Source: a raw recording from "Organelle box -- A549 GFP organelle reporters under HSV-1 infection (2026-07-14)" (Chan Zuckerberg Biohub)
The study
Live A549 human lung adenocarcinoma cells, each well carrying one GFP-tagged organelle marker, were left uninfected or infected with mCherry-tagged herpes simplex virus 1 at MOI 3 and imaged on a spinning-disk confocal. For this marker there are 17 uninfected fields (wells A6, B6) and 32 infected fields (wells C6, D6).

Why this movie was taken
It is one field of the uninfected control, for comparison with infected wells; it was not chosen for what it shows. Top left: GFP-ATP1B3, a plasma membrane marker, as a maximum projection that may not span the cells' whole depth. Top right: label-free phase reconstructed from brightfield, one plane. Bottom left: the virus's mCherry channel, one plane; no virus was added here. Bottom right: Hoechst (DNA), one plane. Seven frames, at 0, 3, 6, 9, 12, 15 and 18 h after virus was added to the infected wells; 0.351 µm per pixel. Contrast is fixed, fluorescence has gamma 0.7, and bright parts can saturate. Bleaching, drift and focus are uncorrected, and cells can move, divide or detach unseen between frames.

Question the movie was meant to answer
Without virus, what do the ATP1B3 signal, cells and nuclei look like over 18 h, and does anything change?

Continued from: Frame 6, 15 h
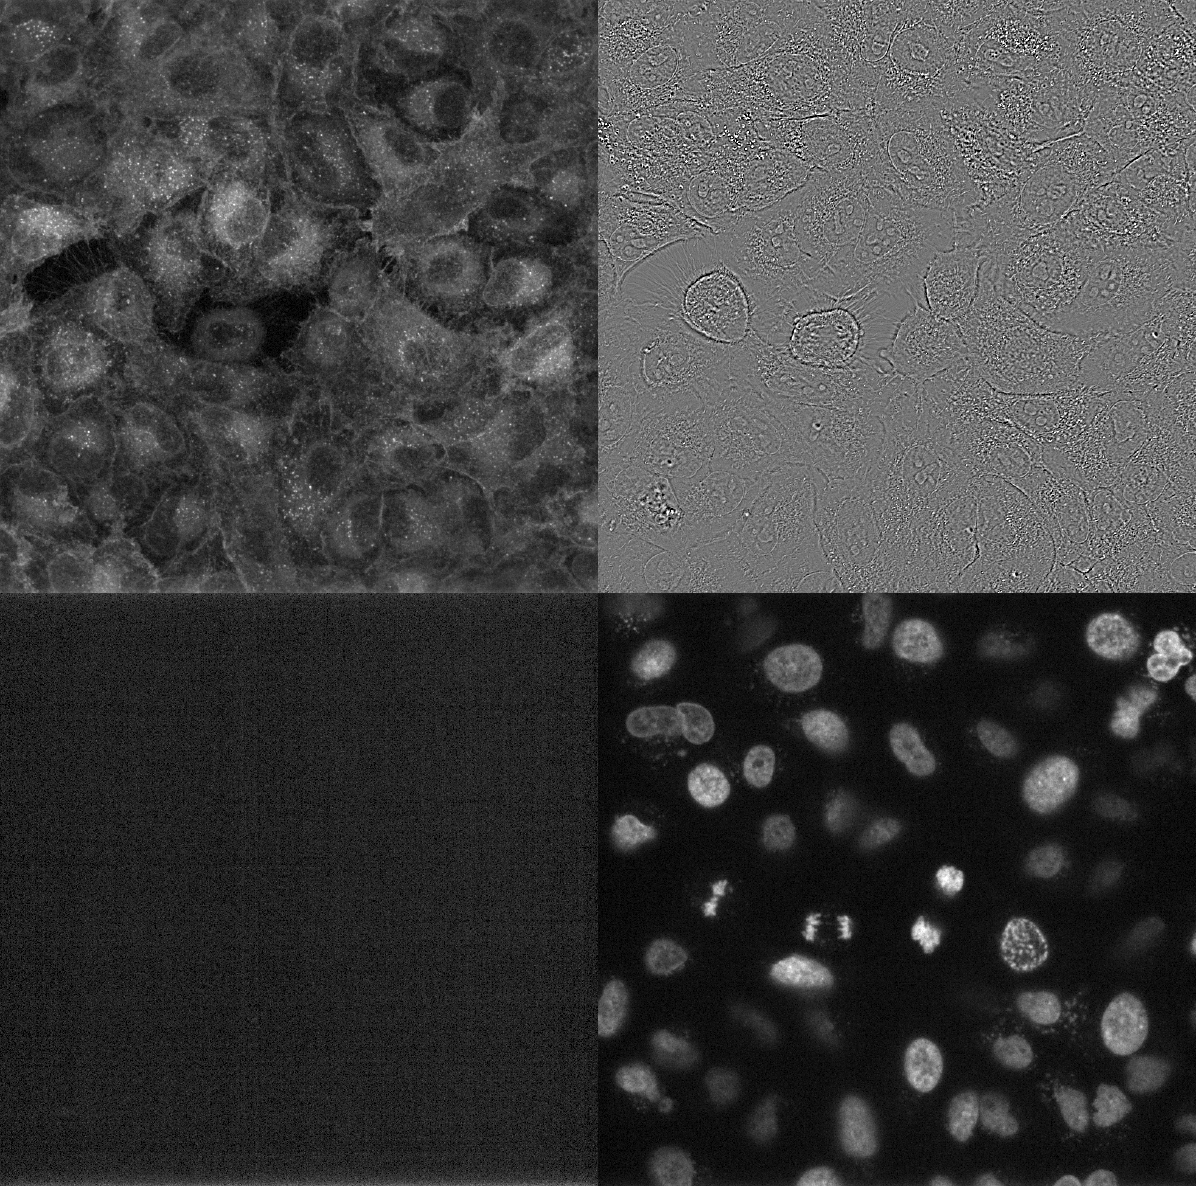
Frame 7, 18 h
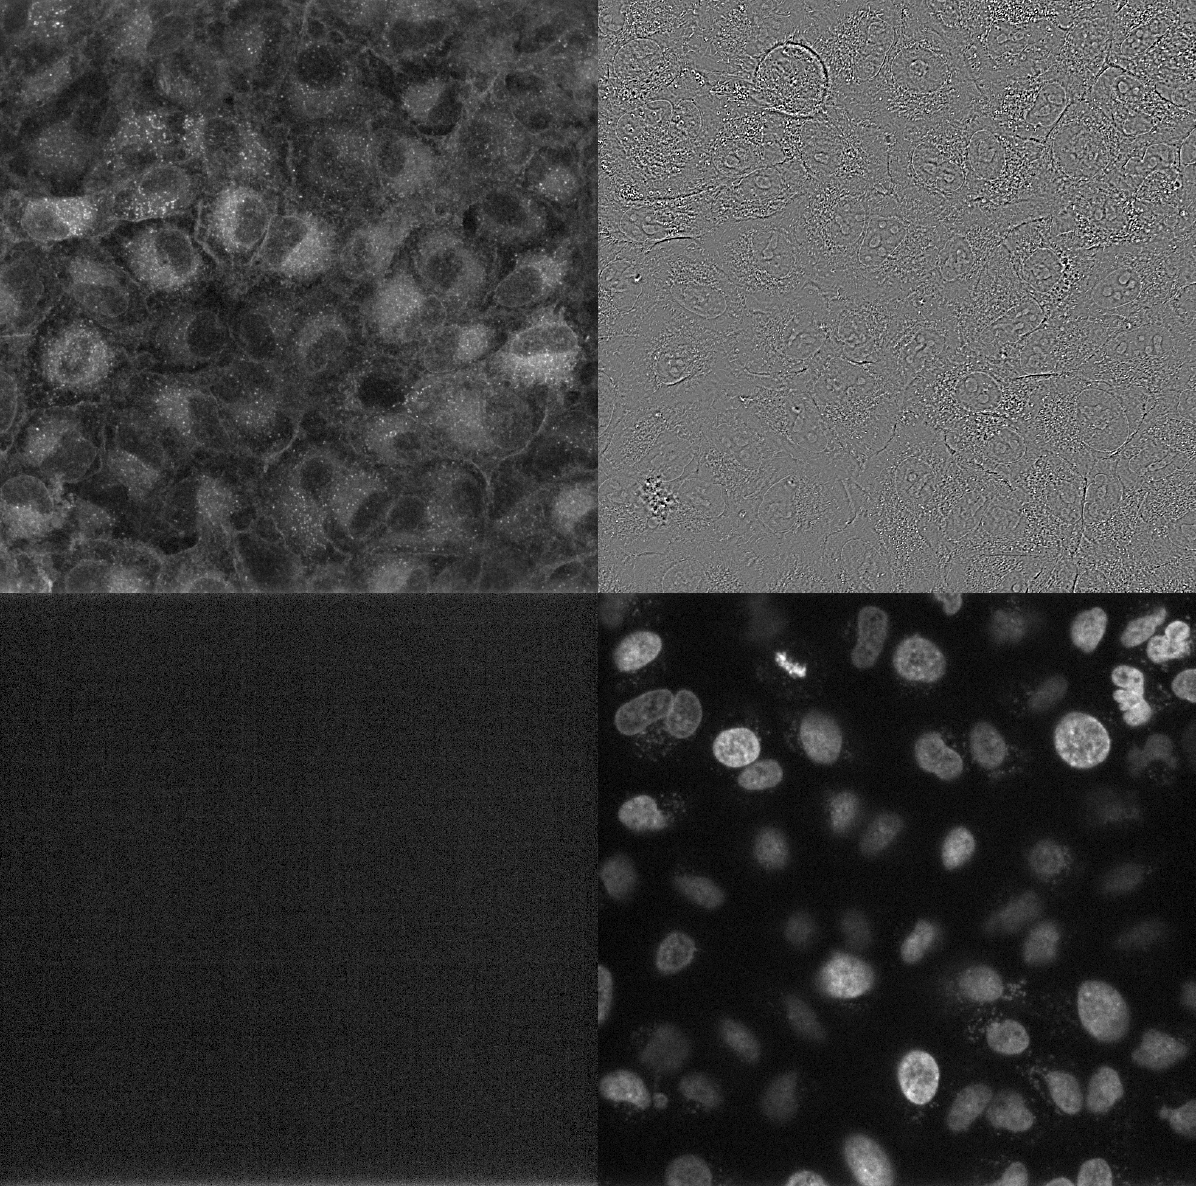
The cluster of mitoses seen at 15 h has resolved, and the uninfected sheet has closed again. The telophase pair probably now shows as two decondensed nuclei about 36 µm apart, having been 21 µm apart. Faint nuclei, about 19 µm apart, flank the anaphase site with no visible bridge, although their poor focus cannot exclude one. Nuclei near the former metaphase bar and the prophase nucleus are plausible daughters. As the rounded cells respread, probably by rebuilding adhesions, they covered the reopened gaps and the retraction fibres disappeared. Division nonetheless continues: a large interphase-like nucleus in the upper sheet has become a narrow metaphase plate inside a rounded cell.

The granular cell's clump is more compact, but its nucleus and small Hoechst-positive body, about 5 µm wide, persist, so a micronucleus or an engulfed fragment is as likely as the cell's own death. The bright lobed nuclei remain, and a second lobed nucleus beside them is now sharp. Hoechst puncta stay prominent beside several nuclei.

ATP1B3 still marks surfaces, contacts and puncta, though fewer free edges remain and one-sided perinuclear patches stand out in many cells, perhaps through crowding or focus. Its mean signal over cells is about a fifth below 0 h, and other uninfected fields fall similarly, so this is baseline drift. With mCherry at background throughout, the 18 h baseline is proliferation and sheet closure without widespread death or gross marker loss.

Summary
These A549 cells grew, divided and closed into a nearly continuous sheet without virus. ATP1B3, the Na⁺/K⁺-ATPase β3 subunit, marked their surfaces, contacts, edge spikes and internal puncta; pump function was not measured. Cells covered about 64% of the field at 0 h, 86% at 6 h, 98% at 12 h and essentially all of it at 18 h. Up to 9 h, covered area and nuclei rose by roughly similar proportions, so cells arriving or being born explain much of the covering, and spreading of each cell less; afterwards the layer became denser.

Mitosis recurred: two cells at 3 h had respread by 6 h, one was in late anaphase or telophase at 9 h, and another was probably in prometaphase at 12 h. Four neighbours spanned prophase to telophase at 15 h, and their rounding reopened gaps that respreading had covered by 18 h. A further cell was then in metaphase. Nuclei in the field roughly doubled, from about 30 to 60, although immigration and focus contribute. mCherry stayed at background, whereas it rose clearly in an infected field.

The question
The movie answers this partly. Without virus, ATP1B3 marks surfaces, contacts and puncta throughout; most nuclei are oval with interphase chromatin, and a few cells are in mitosis. Changes do occur: the sheet closes (0, 6, 9 and 18 h), cells divide (3, 9, 12, 15 and 18 h), and ATP1B3 changes in appearance. By 6 h its puncta carry about half their 0 h share of the signal and stay below it, free edges disappear, and mean signal over cells falls about a fifth by 18 h. Perinuclear signal does not rise across the whole population, but one-sided patches brighten in some cells. Two other uninfected fields show the same directions, with smaller puncta losses. Growth and closure are clear; the ATP1B3 changes could reflect crowding, trafficking or focus, with bleaching perhaps adding to the overall fall. Rounding, gaps, lobed nuclei, granular cells and modest ATP1B3 dimming therefore cannot alone be taken as infection effects. One field at 3 h intervals cannot give rates or typical variation, and brief deaths could be missed.

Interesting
1. Four mitoses lay within about 110 µm at 15 h. They could be related cells sharing cycle timing, a local response to space or density, or chance; another field of this well held about three mitoses at 15 h. Confidence is high for the cluster, low for a cause. Lineage tracking at 5–10 min intervals with a FUCCI reporter, plus spatial statistics across all uninfected fields, would test it.

2. Clustered or lobed nuclei persisted: one bright group near the upper right throughout, and a group near the upper left that had three parts from 3 to 12 h and looked two-part at 15 and 18 h, apparently within one ATP1B3-outlined cell. They could be multinucleate cells or lobed polyploid nuclei after faulty mitosis. Paired and lobed nuclei also occur in other uninfected fields. Persistence is fairly certain, origin uncertain; the thin strands in the 15 h anaphase hint at one route. Z-stacks with lamin and membrane labels, and tracking through division, would help.

3. ATP1B3 formed one-sided juxtanuclear patches in a few cells from 6 h and in more from 12 to 18 h, including near recent divisions; another uninfected well shows them too. This could be a biosynthetic or endocytic pool, or thicker cytoplasm in crowded or incompletely respread cells. Confidence is moderate for the pattern, low for the mechanism. Golgi, ER and endosome co-labelling, surface-only staining and a cytosolic volume marker would distinguish these.

